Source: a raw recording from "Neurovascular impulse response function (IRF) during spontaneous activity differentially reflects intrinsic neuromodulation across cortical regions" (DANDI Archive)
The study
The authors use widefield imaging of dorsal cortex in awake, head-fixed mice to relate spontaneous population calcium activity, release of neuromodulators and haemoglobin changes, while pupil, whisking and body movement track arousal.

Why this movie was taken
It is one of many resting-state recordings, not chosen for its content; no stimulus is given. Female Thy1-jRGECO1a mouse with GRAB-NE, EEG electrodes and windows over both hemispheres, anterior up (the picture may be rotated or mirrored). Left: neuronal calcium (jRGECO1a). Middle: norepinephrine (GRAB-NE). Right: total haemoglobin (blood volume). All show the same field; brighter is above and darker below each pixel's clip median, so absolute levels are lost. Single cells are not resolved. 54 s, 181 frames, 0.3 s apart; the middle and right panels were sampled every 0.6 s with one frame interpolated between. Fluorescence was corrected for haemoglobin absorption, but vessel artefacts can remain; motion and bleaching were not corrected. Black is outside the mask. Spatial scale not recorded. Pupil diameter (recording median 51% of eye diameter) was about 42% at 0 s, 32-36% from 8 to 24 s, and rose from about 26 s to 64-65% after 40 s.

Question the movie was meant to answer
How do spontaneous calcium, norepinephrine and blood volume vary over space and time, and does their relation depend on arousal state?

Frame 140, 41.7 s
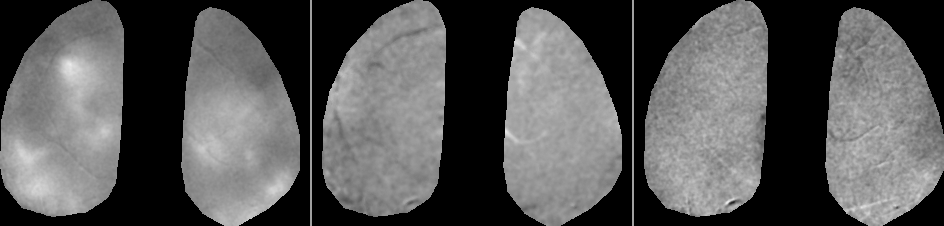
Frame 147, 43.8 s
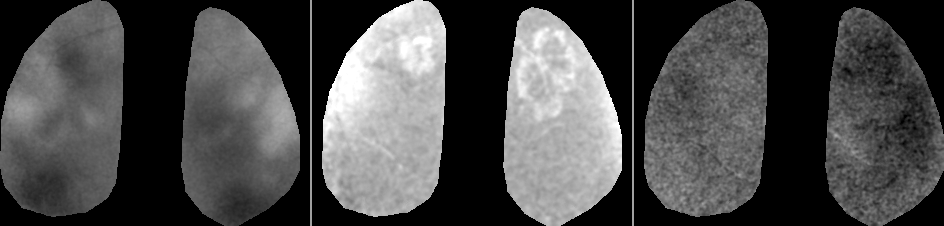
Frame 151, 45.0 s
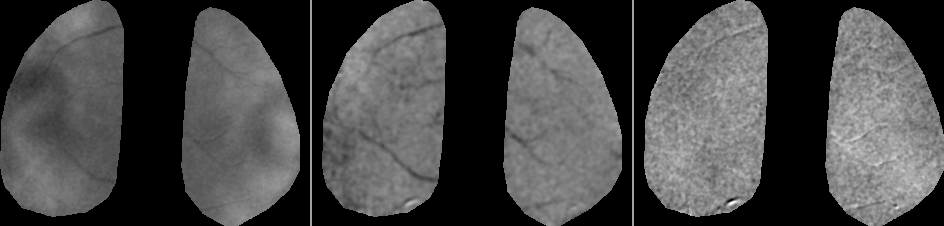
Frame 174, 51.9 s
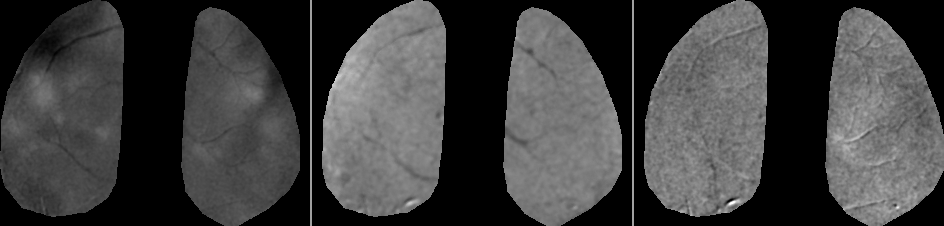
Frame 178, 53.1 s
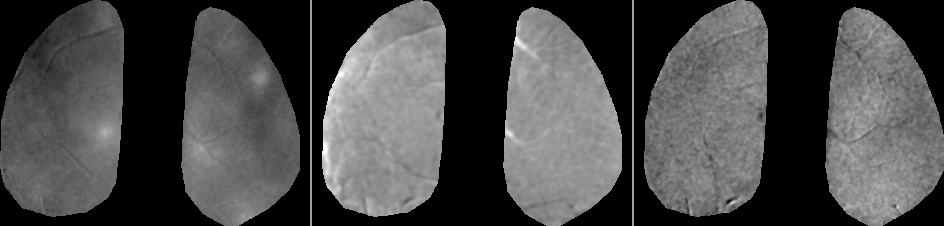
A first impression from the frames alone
A fixed near-midline population fires alone several times, then is active just before the movement-linked burst ignites. Seen: a compact jRGECO1a patch sits at almost the same cortical point at 41.7, 50.7, 51.9 and 53.1 s, and it stays a bright spot inside the broad burst at 53.4 s. At 53.1 s it is the brightest calcium feature in its hemisphere while most cortex is low; 0.3 s later medial and central cortex fires. The notes mention these patches only as a possible starting point at 53.1 s and do not note that the focus recurs. Inference: a small medial node (perhaps retrosplenial or medial parietal) may be a preferred start site or relay for arousal-related bursts. Its isolated firings at 50.7 and 51.9 s did not ignite a burst, so cortical state may decide whether activity spreads. A midline vein edge or shared thalamic input reaching this site first are alternatives.

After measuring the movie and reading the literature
Paired near-midline cortical spots recur but rarely lead
In one resting mouse a small spot of cortex near the midline lit up repeatedly, usually together with its mirror-image spot, but only 3 of 13 sudden rises of nearby activity followed it closely, about what chance would give.

The claimed lead did not pass its tests, and the decisive ones could not be run: full-rate data, atlas registration and stimulation or silencing of the site are not available here.

What is seen is a small, recurring spot of calcium activity near the midline in posterior cortex. It occupies nearly the same point at all four times the reader named, with contrast 1.0-1.8% dF/F over a robust spread of 0.32. Its mirror spot is active above z 2 at 8 of 11 firings, against 9% of all frames, and the two contrast traces correlate at 0.83. Such pairing is common here: other homotopic pairs reach 0.84-0.89. In a second movie of the same mouse, at the vessel-registered position, it fires 3 times with its partner raised each time, although its strength there is ordinary and positions scatter by up to 8 pixels. The count is one mouse and two movies.

It does not reliably lead bursts. Of 13 abrupt rises of left medial cortex, 3 followed a firing within 0.9 s: one clear (53.4 s), one weak (10.8 s) and one in cortex already active (42.3 s). Three of 11 firings were followed by a rise, where shuffling gives 2.3; p was 0.23-0.59 across six thresholds. The second movie adds 0 of 4 rises, or 1 of 12 at a looser threshold. Signals align with medial cortex at zero lag.

Against this reading: at 53.1 s the pair was the only focus well above its own usual range, the centre rose more than its surroundings, and for the 8 largest rises mean contrast beforehand was above chance (p 0.04, uncorrected), weakening without the last event. Yet cortex up to 25-50 pixels away was also rising by 0.5-1.2%, so that frame may show the start of the burst.

Data handling matters. Keeping one frame in three hides leads under 0.3 s. Median subtraction removes absolute level, smoothing and the contrast filter set the apparent spot size, and clipping hides the peak at 53.4 s. None would obviously create a paired spot at matching positions in two recordings (inference), but the 54 s excerpt ends on the one burst that fits and cannot show how often it happens. A vessel cause is unlikely on the left, less surely at the partner, which lies near a fork.

The nearest opened paper, PMC6510533, reports strong bilateral ongoing activity near the midline. What remains is one compact example in one animal. Shared callosal or thalamic input is a plausible but untested cause; the cortical area is unidentified. The source paper was not available beyond its abstract.

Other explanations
(1) Preferred start site or state-dependent gate: about 8%. For: one clear sequence of 13 (53.1 to 53.4 s), plus weaker predecessors at frames 35 (z 2.1, partner z 1.0) and 140 (cortex already active). Against: no precursor at 30.0, 38.7 or 49.5 s; without the last event the patch ranks at the 42nd percentile of cortex before onsets; no lead in the second movie. The tests have little power, and a lead under 0.3 s is open.
(2) Shared thalamic or callosal input reaching the pair together: compatible with the best explanation, not separable here. For: zero-lag r about 0.8.
(3) Vessel, haemodynamic or motion artefact: about 5%. Against: haemoglobin at the patch at 178 is 0.01 uM against -0.02 in the ring; the left patch is at the 18th percentile of haemoglobin variability; the profile is a single-signed bump. For: the partner is at the 56th percentile and close to a vessel fork, and calcium-haemoglobin DoG r is 0.27. Haemoglobin was sampled only every 0.6 s.
(4) Noise: under 2% for the pairing; individual firings near z 2 may be chance.
(5) Activity tied to small movements: not testable, as movement is given as 2 s means.

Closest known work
Nearest opened: PMC6510533 (passages opened; eLife 2019). Same: widefield voltage and calcium imaging in mice performing a task shows strongly bilateral ongoing activity, tending to be highest near the midline, with high homotopic correlation in S1 and medial visual area PM. Different: area-scale correlation, with no single compact recurrent focus and no burst-lead test in the passages read. Left as new: one compact recurring spot pair in one mouse, which is a detail of the same kind.
PMC5328594 (passages opened; eLife 2017): repeated mesoscale motifs in spontaneous activity over sensory, retrosplenial and parietal cortex; spike-triggered maps, not burst precursors.
PMC13313688 (passages opened; eLife 2026): retrosplenial cortex is the first dorsal area to discriminate context after a whisker stimulus; task-evoked, so a remote parallel.
PMC7835516 (not opened, search result): focal, variable onset of bursts under isoflurane in rats; a loose parallel.

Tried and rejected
Systematic lead over bursts: not found by event alignment, lagged correlation or circular shift, at several thresholds. 'Fires alone': narrowed to a pair that sometimes fires with other foci; an earlier reading that remote foci were always co-active was too strong, as at frames 140 and 174 they were at their usual level. Rise around the patch as mere halo: the rise extends to 25-50 px, so halo alone is unlikely (inference). Vessel or haemoglobin artefact: disfavoured. A stronger focus at (83,137) in the same-mouse movie is not the same place after registration. One script ran out of memory and was rerun subsampled. The mutant-sensor control has no calcium panel and was not opened.

